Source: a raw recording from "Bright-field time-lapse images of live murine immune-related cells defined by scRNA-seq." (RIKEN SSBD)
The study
The depositors filmed single live mouse cells, then isolated each with an automated cell picker and profiled it by single-cell RNA sequencing, which gave its type. One set covers three cell lines (T cell, leukemia, hematopoietic progenitor), apparently imaged as a mixture (inferred from the file name); another covers primary blood CD4+ T, CD8+ T and B cells.

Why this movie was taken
It is one of many recordings collected to pair label-free images with a sequencing-defined cell type, and was not chosen for any event. This cell was assigned to the hematopoietic progenitor line. Greyscale bright field, one focal plane, 20x objective, Nikon Ti2-E inverted microscope; brightness is optical contrast and depends on focus, not a reporter. 30 frames, 1 min apart, 0 to 29 min. The field is 32 x 32 µm (0.08 µm per pixel after 4x enlargement of 100 x 100 px frames, so fine detail is limited). The crop appears re-centred on the cell in each frame, so travel cannot be read. Any other cell in view is of unknown type. No treatment or control is recorded; medium, temperature and substrate are unknown.

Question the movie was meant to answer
No specific question is stated; neutrally, what do this cell's shape, outline and internal texture look like over 29 min, and do they change?

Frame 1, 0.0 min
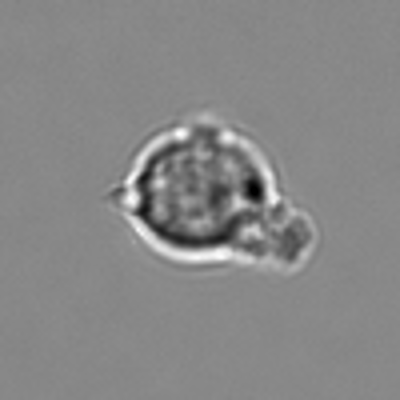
This is a single mouse hematopoietic progenitor, a suspension-type blood precursor whose nucleus usually fills much of the cell. Beneath its membrane lies an actomyosin cortex: in such cells generally, cortical tension keeps the body round, while local actin polymerization pushes out lamellipodia, and local weakening or detachment of the cortex lets pressure drive out blebs. The recording asks, without any label or treatment, how steady this shape and texture are over half an hour in a cell later typed by its RNA.

The cell is already polarized rather than resting as a sphere. Its body, about 11–12 µm across, keeps a smooth, highly refractile rim, as expected of a rounded, tensioned cell. On one flank, though, it extends a broad, low-contrast lobe reaching roughly 3–4 µm beyond the body, probably a thin, actin-driven protrusion; its irregular outline and internal structure argue against a simple bleb, but an attached cell fragment is not excluded. A small pointed tip lies nearly opposite, perhaps a retraction remnant or tail, and a small bulge interrupts the rim on a third side. Granular contrast fills the interior, with one dense spot near the lobe, possibly a granule or vacuole; no nuclear boundary can be drawn. The intact rim suggests a live cell, and whether the lobe remodels will test these readings.

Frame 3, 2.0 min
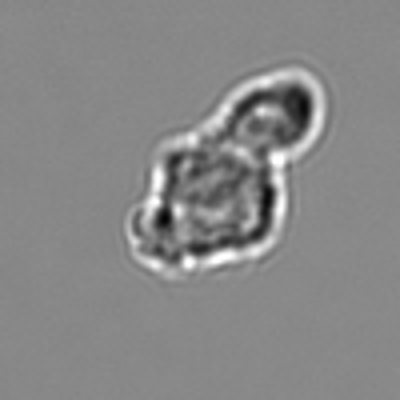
The progenitor is now reshaping its whole body within minutes, which points to an active cortex. By 1 min the body is an egg-shaped, smooth-rimmed mass with one granular lobe about 5 µm wide on its flank. By 2 min a thick, highly refractile lobe stands on that general side, drawn out to about 7–8 µm long but only 5–6 µm wide, while the body has become slightly smaller and angular. Probably cortical contraction squeezed cytoplasm through a weaker region of cortex, and the lobe filled by flow, as in amoeboid, bleb-based movement; actin polymerization could also contribute. A smaller lobe with a dense spot beside it now sits nearly opposite.

The lobe's position relative to the body cannot be traced reliably at one frame per minute, so the first lobe may have swung round with a rolling cell or been replaced. The rapid thickening weakens my earlier reading of a purely thin protrusion, and the continuous outline makes an attached fragment less likely. A sharp notch marks one side of the lobe's base, but the other flank runs smoothly into the body, so the connection is about as wide as the lobe and does not show division. Bright spots inside the lobe suggest that granules can enter it.

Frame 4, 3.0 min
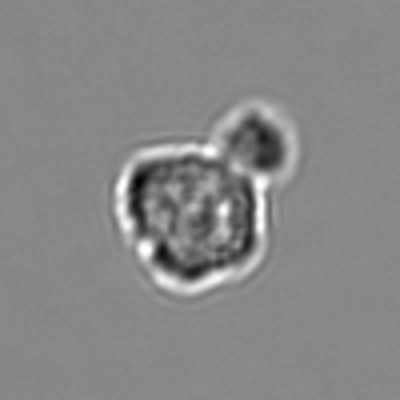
The progenitor is drawing its main lobe back and rounding up. Within a minute the lobe shortens from about 7–8 to 5–6 µm, overall length falls from about 20 to 17 µm, and the body widens from about 10–11 to 12 µm. The lobe's width stays near 5–6 µm and its neck near 5 µm, so it has retracted along its axis rather than tightened at its base. This exchange suggests that cytoplasm is flowing back into the body. In other cells, blebs retract over a minute or two as a new cortex forms beneath their membrane and myosin contracts it [PMC4632591], and that may happen here. The smaller opposite lobe is also gone, leaving a shallow notch with a dense patch beside it, so retraction is not confined to one pole.

The lobe's softened rim suggests that it tilted out of the focal plane, so part of its apparent shortening may be optical. The body's growth and the lost second lobe support real reshaping, although rolling could contribute. The bright internal spots may be vesicles or merely focus effects.

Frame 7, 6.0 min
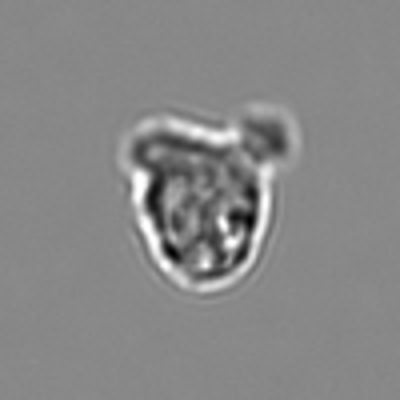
The progenitor keeps redistributing its protrusions and, by 6 min, concentrates them at one end. The main lobe pales and shrinks to about 4 µm by 5 min, while small, faint bulges appear around the body at 4 and 5 min. One, on the flank facing away from the lobe, lies at much the same site in both frames; the others change place and are gone a minute later. Such brief bulges fit local cortical weakening followed by repair, although protrusions tilting through focus would look similar.

By 6 min a broad shoulder has pushed out beside the old lobe, with a sharp notch at its far edge, while the opposite end tapers into a smooth, continuous rim; the body is now about 14 µm long, up from 12. The cell is probably contracting its sides and rear and driving cytoplasm forward, perhaps with actin polymerization widening the front. The brightest granules lie in the tapered half, as if organelles were left out of the new protrusion. The rounding up I described at 3 min was therefore only transient, and the lobe's steady position since then argues against much rolling.

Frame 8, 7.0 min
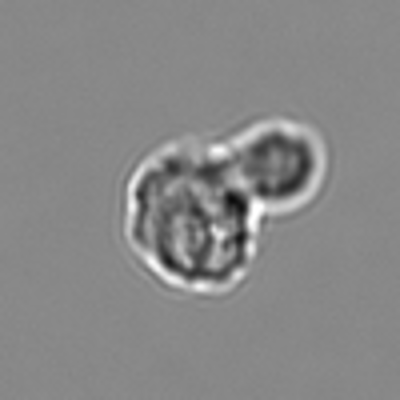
The progenitor has shifted its protrusive activity from the broad shoulder back into the older lobe. Within one minute the shoulder and its sharp notch disappear into a rounder body, which shortens from about 14 to 12 µm, while the lobe swells from about 5 to 6–7 µm across. Pressure probably drove cytoplasm through the roughly 5 µm neck as the shoulder's cortex recovered and contracted. The lobe's smooth, nearly circular outline and sparse granules suit a bleb-like expansion better than a flat lamellipodium, and the brightest granules stay behind in the body. Part of the lobe's growth may be optical, since its rim has also come into focus.

The shoulder I read at 6 min as a forming front was therefore short-lived. The body's rim is now slightly scalloped beside the lobe and interrupted by a faint bulge where the shoulder stood, perhaps from a slackened or locally weak cortex. The narrow neck still gives no evidence of division.

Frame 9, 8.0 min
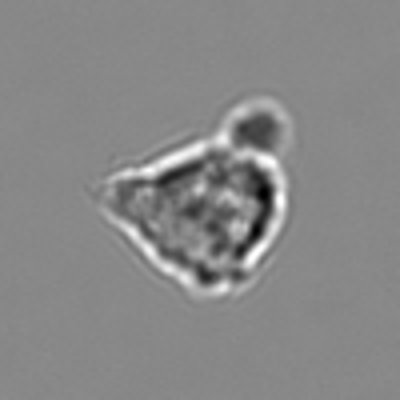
The progenitor has drawn its body out into a teardrop while its lobe shrinks again, so the swelling at 7 min was not sustained. The body lengthens from about 12 to 15 µm and tapers to a narrow tip well away from the lobe, with nearly straight flanks and a broad, rounded opposite end. Straight flanks suggest a surface under tension: the tip may be a tail held by adhesion as the rest contracts or pulls away, or a new actin-driven protrusion. Because the crop is re-centred, I cannot tell front from rear.

The lobe falls from about 7 to 5–6 µm across its outer rim, and much of its cytoplasm has probably returned to the body. A nearly continuous bright rim now crosses its base, which could mean a tighter neck or simply a lobe tilted over the body's edge. The lobe's paler rim favours some tilt, and its size loss may be partly optical. Detachment is not shown.

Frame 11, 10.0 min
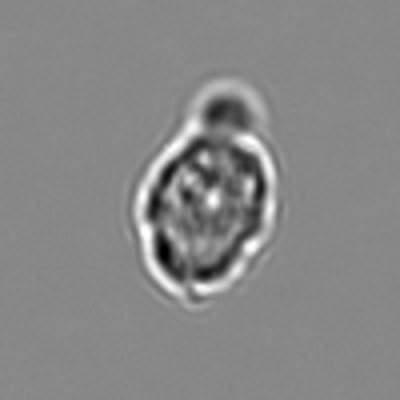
The progenitor pulls in its tapered end and rounds into a compact oval, so the teardrop was another short-lived shape. By 9 min the tip has shortened to a knob about 2–3 µm wide behind a pinched base, and the once-straight flanks are curved and uneven. By 10 min no knob remains, and the body is about 13 by 11 µm, down from about 15 µm long. Loss of adhesion followed by cortical contraction could produce this recoil, but so could retraction of a failed protrusion. Some rotation or tilting may add to the change.

The lobe persists at about 5–6 µm, so it did not visibly take up the taper's contents. At 9 min its outer flank runs smoothly into the body and its base is open; at 10 min the crossing rim still has a gap. This favours tilt over a tightening neck at 8 min. A faint bulge opposite the lobe at 9 min leaves only a small nick and slight swelling, consistent with local cortical repair.

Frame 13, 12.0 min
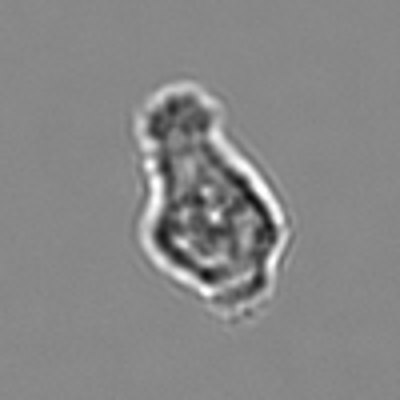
The progenitor drives a large share of its cytoplasm into the persistent lobe, then loses the sharp boundary between lobe and body. By 11 min the lobe has swollen from 5–6 to about 7.5 µm across, its largest yet, while the body narrows from about 11 to just under 10 µm. A loss of that size is roughly what filling the lobe would require, so the swelling is not only better focus. The smooth, rounded outline fits pressure-driven expansion through a roughly 5 µm neck.

By 12 min the lobe has shrunk to about 6–7 µm with a rough, granular margin, and the neck has opened into a tapered shoulder. Actin has probably reassembled beneath the lobe's membrane and begun contracting it, with cytoplasm returning to the body; renewed actin protrusion could also roughen its edge. The shoulder is pale, and the brightest granules remain in the body. This reopening argues against cytokinesis despite the two-lobed shape at 11 min.

A low-contrast cap about 5 µm wide has emerged at the opposite end, near the flank notched at 11 min. A bright line crosses its base, perhaps the former cell edge or overlapping membrane, so the cap may be a new bleb or a thin protrusion.

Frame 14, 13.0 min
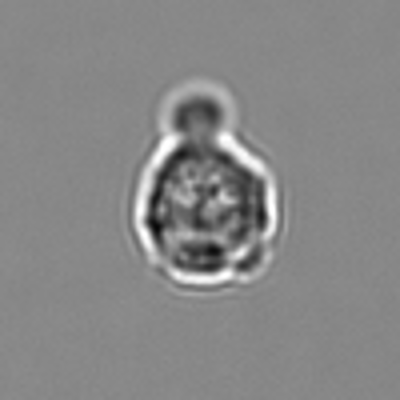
The progenitor contracts along its length and rounds up again, so the open, tapered shoulder at 12 min was transient. Overall length falls from about 19 to 16 µm, and the shoulder is absorbed into a broad body about 12 by 11 µm with a strong, nearly continuous rim. Cortical tension probably drove cytoplasm from the shoulder back into the body, leaving the lobe on a neck now only about 3 µm wide. The lobe's dense core has shrunk, but its soft halo shows it has left the focal plane, so neither its true size nor the loss of its granular margin can be judged. The gap in the rim still suggests continuity with the body, not separation.

The opposite cap has shrunk from about 5 to 3 µm, with a bright arc still at its base. This favours a retracting bleb, the arc perhaps marking older cortex, though overlapping membrane remains possible. Finer internal texture now reaches toward the neck, through organelle movement or changed focus.

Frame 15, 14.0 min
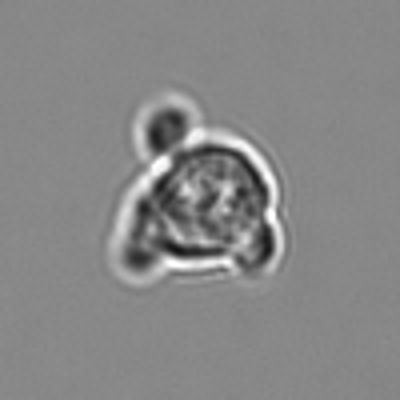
The progenitor breaks out of its rounded state by pushing at two corners of the body, so the compaction at 13 min lasted no more than a minute or so. A new lobe about 4 µm wide extends from a flank that had shown only a thin patch of rim. The cap on the other flank has widened to about 4–5 µm and lost the bright arc at its base. This reopening corrects my 13 min reading of a simply retracting bleb: cytoplasm probably re-entered the cap as older cortex beneath it broke down, although a tilt could also hide the arc.

The rim between them stays strong and nearly straight, suggesting a taut cortical segment that directs pressure to weaker neighbouring sites. Meanwhile the main lobe stays about 5 µm across with a dense core near 3 µm, so the new corners fill without a visible loss from it, and its neck narrows but remains open. The lobe also sits about 20° farther around the body, so some rotation is likely. The finely textured central mass stays rounded, with a curved line separating it from the new lobe; it may include the nucleus.

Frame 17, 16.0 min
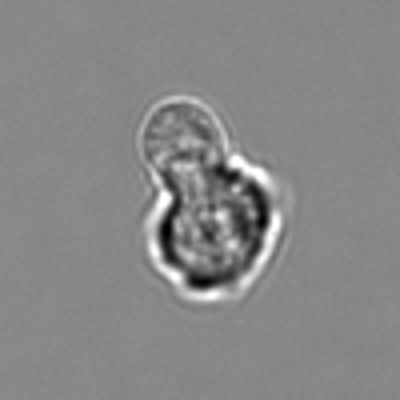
The progenitor first withdraws both corner protrusions, then reopens its main lobe. By 15 min the lobes that stood out at 14 min are gone, apart from a faint fringe on one flank, and the body is a nearly smooth-rimmed oval about 13 by 11 µm, so local cortical repair and contraction probably took under a minute; rotation could hide some of either lobe.

By 16 min the body is about 10–11 µm across with a scalloped rim, and the main lobe has widened from about 5.5 to 6.5 µm on a broad, open neck. Contraction of the body probably drove cytoplasm through this neck: faint streaks run along it, and the lobe contains fine texture, while the brightest granules remain in the body. The lobe's smooth, round outline suits pressure-driven filling. Its hair-thin rim and low contrast mainly show that it has come into the focal plane while the body has not, so they say little about how much cortex lines it, and part of the gain in width may be optical. A band across its base may be remnant cortex or overlapping membrane. The open neck again argues against division.

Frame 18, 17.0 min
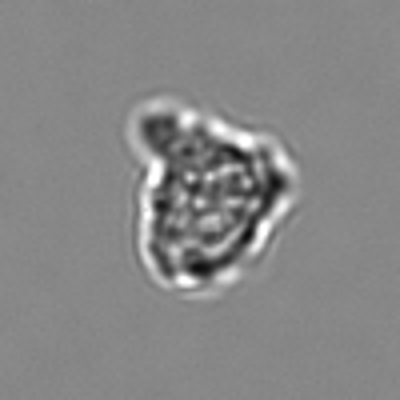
The progenitor takes most of its bulging lobe back into the body and becomes a wedge, with cytoplasm redistributed rather than the cell simply rounding up. The 6.5 µm lobe is reduced to a soft-edged knob about 4.5 µm across, its waist is now a broad shoulder, and the body widens from about 10–11 to 12 µm while overall length barely changes. Contraction of cortex inside the lobe could have driven this return, as in retracting blebs. The thicker rim around the knob does not show that new cortex formed, because the knob has also left the focal plane.

The progenitor pushes out a blunt corner on the adjoining flank, with a pale line across its base, perhaps older cortex. Returning cytoplasm may have driven this outward, but actin polymerization or rotation could contribute. Bright granules now lie nearer the former neck, so they are less strictly confined to the rear. An inner arc parallels the opposite margin, possibly the nuclear edge, but this remains unproven.

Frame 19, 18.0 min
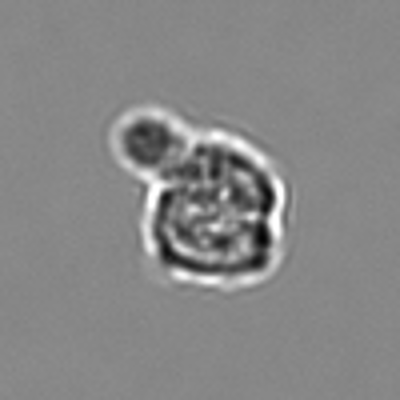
The progenitor pushes its main lobe out again and squares off its body, so the withdrawal at 17 min lasted only about a minute. The soft knob becomes a smooth, round lobe about 5 µm across that stands farther from the body, so it has extended more than it has widened, while the blunt corner on the adjoining flank disappears and the body narrows from about 12–13 to 11 µm. Contraction of that corner probably returned cytoplasm to the body and helped refill the lobe through a neck about 4–5 µm wide. Finely granular material runs through this neck, but the brightest granules stay in the body. The lobe has also sharpened, so part of its gain may be optical.

A shallow indentation now marks the flank where the corner stood, perhaps uneven cortical contraction or the seam between two cortical segments; it is one-sided and gives no evidence of a cleavage furrow. The inner arc has lengthened and follows the reshaped far margin, so it may be an optical fringe of the rim, weakening the nuclear-edge reading.

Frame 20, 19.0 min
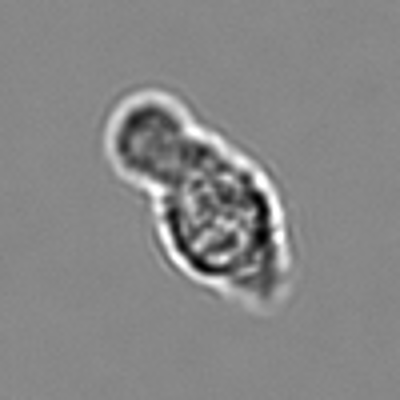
The progenitor squeezes its flanks and stretches along one axis, pushing material out at both ends. Overall length grows from about 18 to 21 µm, while the body narrows from about 11 to under 10 µm. The main lobe widens from about 5 to nearly 7 µm, and its neck opens into a smooth shoulder filled with fine granules. Lateral cortical contraction probably raised internal pressure and drove cytoplasm into this lobe, although improved focus may exaggerate its gain. The brightest granules still stay in the body.

At the opposite end, a low-contrast cap about 4 µm wide appears beyond the thick rim, with a pale line across its base. This resembles the 12 min cap and is probably a bleb over older cortex, but a thin actin-driven protrusion or tail is possible. The flank indentation has vanished, so it was a passing cortical irregularity rather than a furrow. The long inner arc is also gone, further weakening its reading as a nuclear edge.

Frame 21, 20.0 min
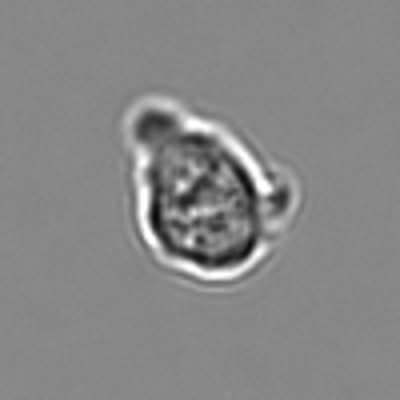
The progenitor reverses its stretch and pulls itself back together. Overall length falls from about 21 to 16–17 µm while the body widens from about 10 to 11 µm, and the open shoulder is absorbed into it, so contraction probably returned cytoplasm to the body. The main lobe shrinks from nearly 7 to about 4.5 µm and loses its granular detail, although its blurred edge means defocus exaggerates the loss.

The terminal cap has vanished under a smooth rim, and a thin-edged bulge about 5–6 µm wide and 2–3 µm tall now stands on the adjoining flank, where the thick rim is interrupted. This fits a new bleb escaping through weak cortex as pressure persists. The cap could instead have shifted, but the lobe barely moved around the body, so simple in-plane rotation does not explain it; out-of-plane rolling could. Bright spots now lie across the body, weakening the idea that granules are held at one end.

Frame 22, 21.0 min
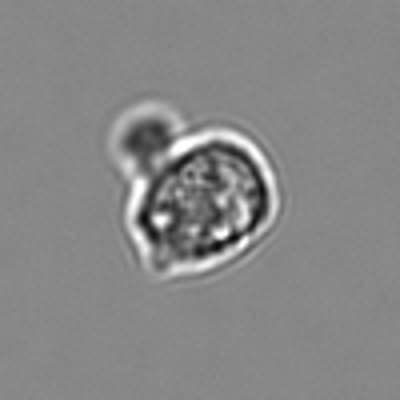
The progenitor withdraws its flank bleb and rounds most of its body, while keeping the main lobe on a narrower connection. The thin-edged bulge of 20 min is gone and the outline runs smoothly across its flank, so the bleb was probably pulled in by contraction within about a minute, though rolling could hide it and the rim itself does not report cortex. The body widens from about 11 to 12 µm.

The lobe spreads from about 4.5 to 5–5.5 µm, but its softer edge suggests it moved farther from focus, so inflow is not shown. A dense stem about 1.5 µm wide now links it to the body through a gap in the rim, favouring continued connection over separation.

On another side, the body pushes out or is pulled into a blunt corner about 2 µm wide, where the rim is thinner: a new small bleb or an adhesive point are both possible. Bright spots now lie near this corner and along the far margin, probably displaced by flow or rolling, although focus alone could brighten them.

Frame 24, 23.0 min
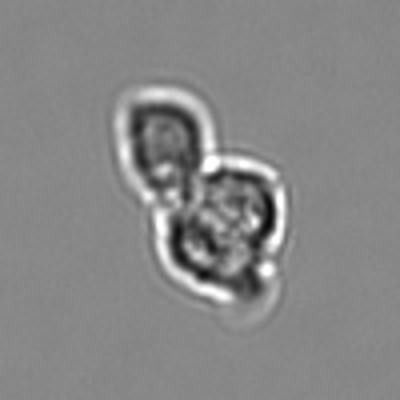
The progenitor stretches along the axis of its main lobe and then pumps cytoplasm into both ends. By 22 min the blunt corner is gone, which favours a brief bleb over a stable adhesion, and the body tapers opposite the lobe to a dense knob about 2 µm wide. By 23 min the body has narrowed from about 11 to 10 µm, while the lobe has grown from about 5 to 7 µm across and 9 µm long. Contraction of the body probably drove this transfer, although the lobe has also returned to focus.

The neck is now about 5 µm wide, so the thin stem at 21 min was a brief constriction or partly a tilted view. Bright spots lie in the neck and the lobe's base, as they did inside the lobe at 2 min, so granules can probably enter with the flow. The lobe is elongated, unlike a simple spherical bleb, which may mean that a cortex or cytoskeleton inside it already constrains its shape.

At the knob's site, a pale cap about 5 µm wide swells through a gap in the rim, probably a fresh bleb.

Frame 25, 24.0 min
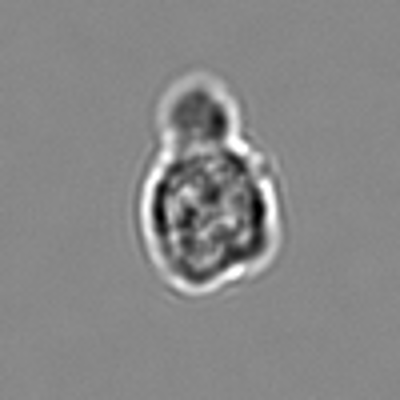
The progenitor reverses its two-ended stretch and draws cytoplasm back into its body. Overall length falls from about 21 to 18 µm, the body widens from about 10 to 11 µm, and the main lobe shrinks from about 7 to 5.5 µm across. Contraction of cortex within the lobe could drive this return, but no cortex is visible here and the lobe's softer edge means defocus adds to the loss. The neck stays about 5 µm wide, again without sign of division. The bright spots seen there no longer stand out, so granules probably flowed back with the cytoplasm, or left focus.

The pale terminal cap is gone and a thick rim closes most of that end, so the bulge there was brief. Beside it, across a shallow notch, the body bulges into a blunt, softer-rimmed corner: a new bleb or the shifted cap. The lobe has swung about 30° around the body, so bending or rotation contributes. A small break in the rim beside the lobe's shoulder may mark locally weak cortex.

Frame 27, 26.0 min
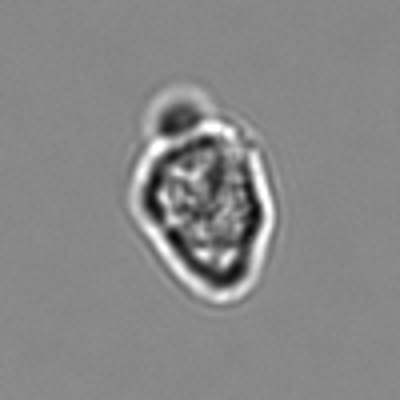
The progenitor blows out its flank corner and withdraws it, then stretches its body away from the main lobe. By 25 min the corner beside the old terminal cap has swollen into a pale-edged wedge reaching about 3 µm beyond the rounded, finely textured central mass. This favours a bleb or broader protrusion filled by cytoplasm. By 26 min the wedge is gone, and the body has lengthened from about 11–12 to 14–15 µm, tapering opposite the lobe.

The taper has straight flanks and bright granules near its tip, so it is probably an extension or tail under tension rather than a rounded, fresh bleb, recalling the 8 min teardrop. Cortical contraction could have pushed cytoplasm there, although rolling may contribute.

The main lobe's visible dense core shrinks although its outer width stays near 5 µm, and a nearly continuous rim now crosses its base; its blurred halo makes tilt likely, so detachment is not shown. A rim gap under a faint arc beside the lobe may be another weak cortical site. The gap seen near there at 24 min had closed by 25 min.

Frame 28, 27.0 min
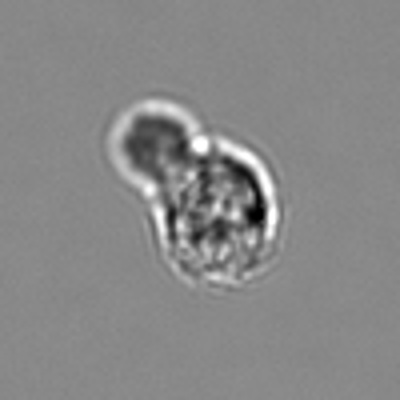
The progenitor collapses its taper and refills the main lobe, again exchanging cytoplasm between opposite ends. The body shortens from about 14–15 to 12 µm and narrows from about 11 to under 10 µm, while the lobe widens from about 5 to 6.5 µm. Contraction probably drove this flow, although the lobe has also returned towards focus. No rim now crosses its base, and fine texture runs through an open neck about 5–6 µm wide, supporting my reading that tilt, not closure, made the lobe look cut off at 26 min.

The taper has given way to a broad end with a thin, broken margin and crisp granular texture reaching almost to it, so the tail I proposed was short-lived. A thin, crisp edge most simply means that this end now lies flat in the focal plane, as a spreading, flattened margin would; local weakening of cortex is possible but not shown. The rim gap beside the lobe is no longer visible. The lobe has swung partway around the body, so rotation or bending also contributes.

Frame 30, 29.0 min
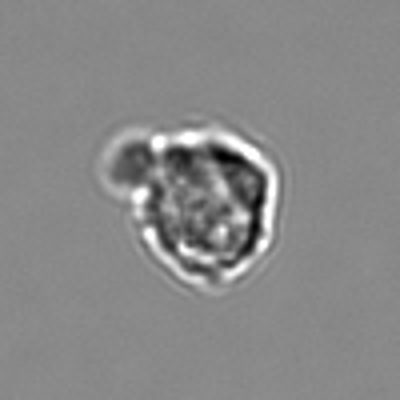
The progenitor ends the recording with another pump-and-withdraw cycle. At 28 min the lobe is strongly outlined and about 7 µm across, with fine texture running through a broad neck, while the body narrows to 9–10 µm. By 29 min the body is a compact, angular mass about 13 by 11–12 µm, and the lobe is only about 5 µm wide. Body contraction probably filled the lobe, and cortex in the lobe then returned its contents, although its blurred halo means defocus exaggerates the loss.

The far end has regained a thick rim, so its thin margin at 27 min was temporary. At 28 min a small knob stands there and a faint bulge crosses a rim gap on the adjoining flank; by 29 min pale lines lie inside similar sites, perhaps older cortex left behind blebs, or membrane folds.

Over 29 min the progenitor never settles: its outline changes within about a minute while one lobe apparently persists, its bearing swinging through roughly half a turn. Pressure-driven blebbing best fits the short-lived bulges. The lobe, however, far outlasts the 1–2 min retraction of blebs in other cells [PMC4632591], so it may be a uropod-like pole into which cytoplasm is pumped. Actin, myosin and net migration remain untested, and no division is seen.

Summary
This progenitor behaves as a pressurized body inside a contractile cortex. Contraction probably raises internal pressure and drives cytoplasm into protrusions, and contraction within them probably pulls it back. Already polarized at 0 min, the cell reshaped its body by 2 min and afterwards apparently kept one main lobe. That lobe alternated between about 5 µm and 6.5–7.5 µm across, most clearly large at 7, 11, 16, 19, 23 and 27–28 min, and shrank again within one to two minutes. The body tended to be narrower when the lobe was large, which supports real transfer of cytoplasm, although the lobe was also usually in better focus then. Other protrusions came and went: a shoulder at 6 min, tapers at 8 and 26 min, corner lobes at 14 min, caps opposite the lobe at 12, 19 and 23 min, and a flank bulge at 20 min. Meanwhile the lobe's bearing swung through roughly half a turn, in steps with pauses and reversals. Rounding at 13, 15 and 21 min never lasted. The open, granular neck at 12 and 16 min argues against cytokinesis, and no division or detachment was seen.

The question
The movie answers this partly. Shape and outline clearly change: a round body with a side lobe (0 min) becomes a teardrop (8 min), a two-part cell with a thin-rimmed lobe (16 min), a compact oval with a lobe on a thin stem (21 min) and an angular mass (29 min). The rim alternates between thick, continuous stretches and thin or interrupted ones, but its thickness follows focus and does not measure cortex. Internal texture stays granular and rearranges, but one focal plane cannot separate organelle movement from tilt or refocusing, and no nucleus can be identified with confidence. True volume, net migration and the molecular cause remain unanswered. One cell cannot show what is typical of this line: of three other progenitors viewed, one also carried a lasting side knob, one made only passing lobes and one stayed nearly round.

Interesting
1. The main lobe outlasts an ordinary bleb, which in other cells retracts in 1–2 min [PMC4632591]. It may be a uropod-like pole, as in cultured human CD34+ progenitors, whose uropods carry moesin, CD43 and CD44 [PMC2794375], or a lasting zone of weak membrane–cortex attachment. Confidence is moderate for persistence and low for mechanism. Faster 3D imaging of actin, myosin and moesin or CD44, with net travel recorded and myosin inhibited, would test this.

2. Pale lines cross the bases of several caps and corners (12, 14, 17, 19 and 29 min). They could be old cortex left behind as membrane bulges beyond it, like the F-actin scars of Dictyostelium blebs [PMC5532237], or folded membrane. Confidence is low to moderate. Paired membrane and actin labels would distinguish them; an actin band that fades while new cortex forms outside it would support the first.

3. The brightest granules mostly stay in the body, yet bright spots lie in the lobe or its base at 0, 2 and 23 min. The neck may therefore slow organelles rather than exclude them. Confidence is low because focus alters brightness. Lysosome, mitochondrial and nuclear dyes imaged in 3D would test it; adding annexin V would check whether stress or early apoptosis drives the blebbing.

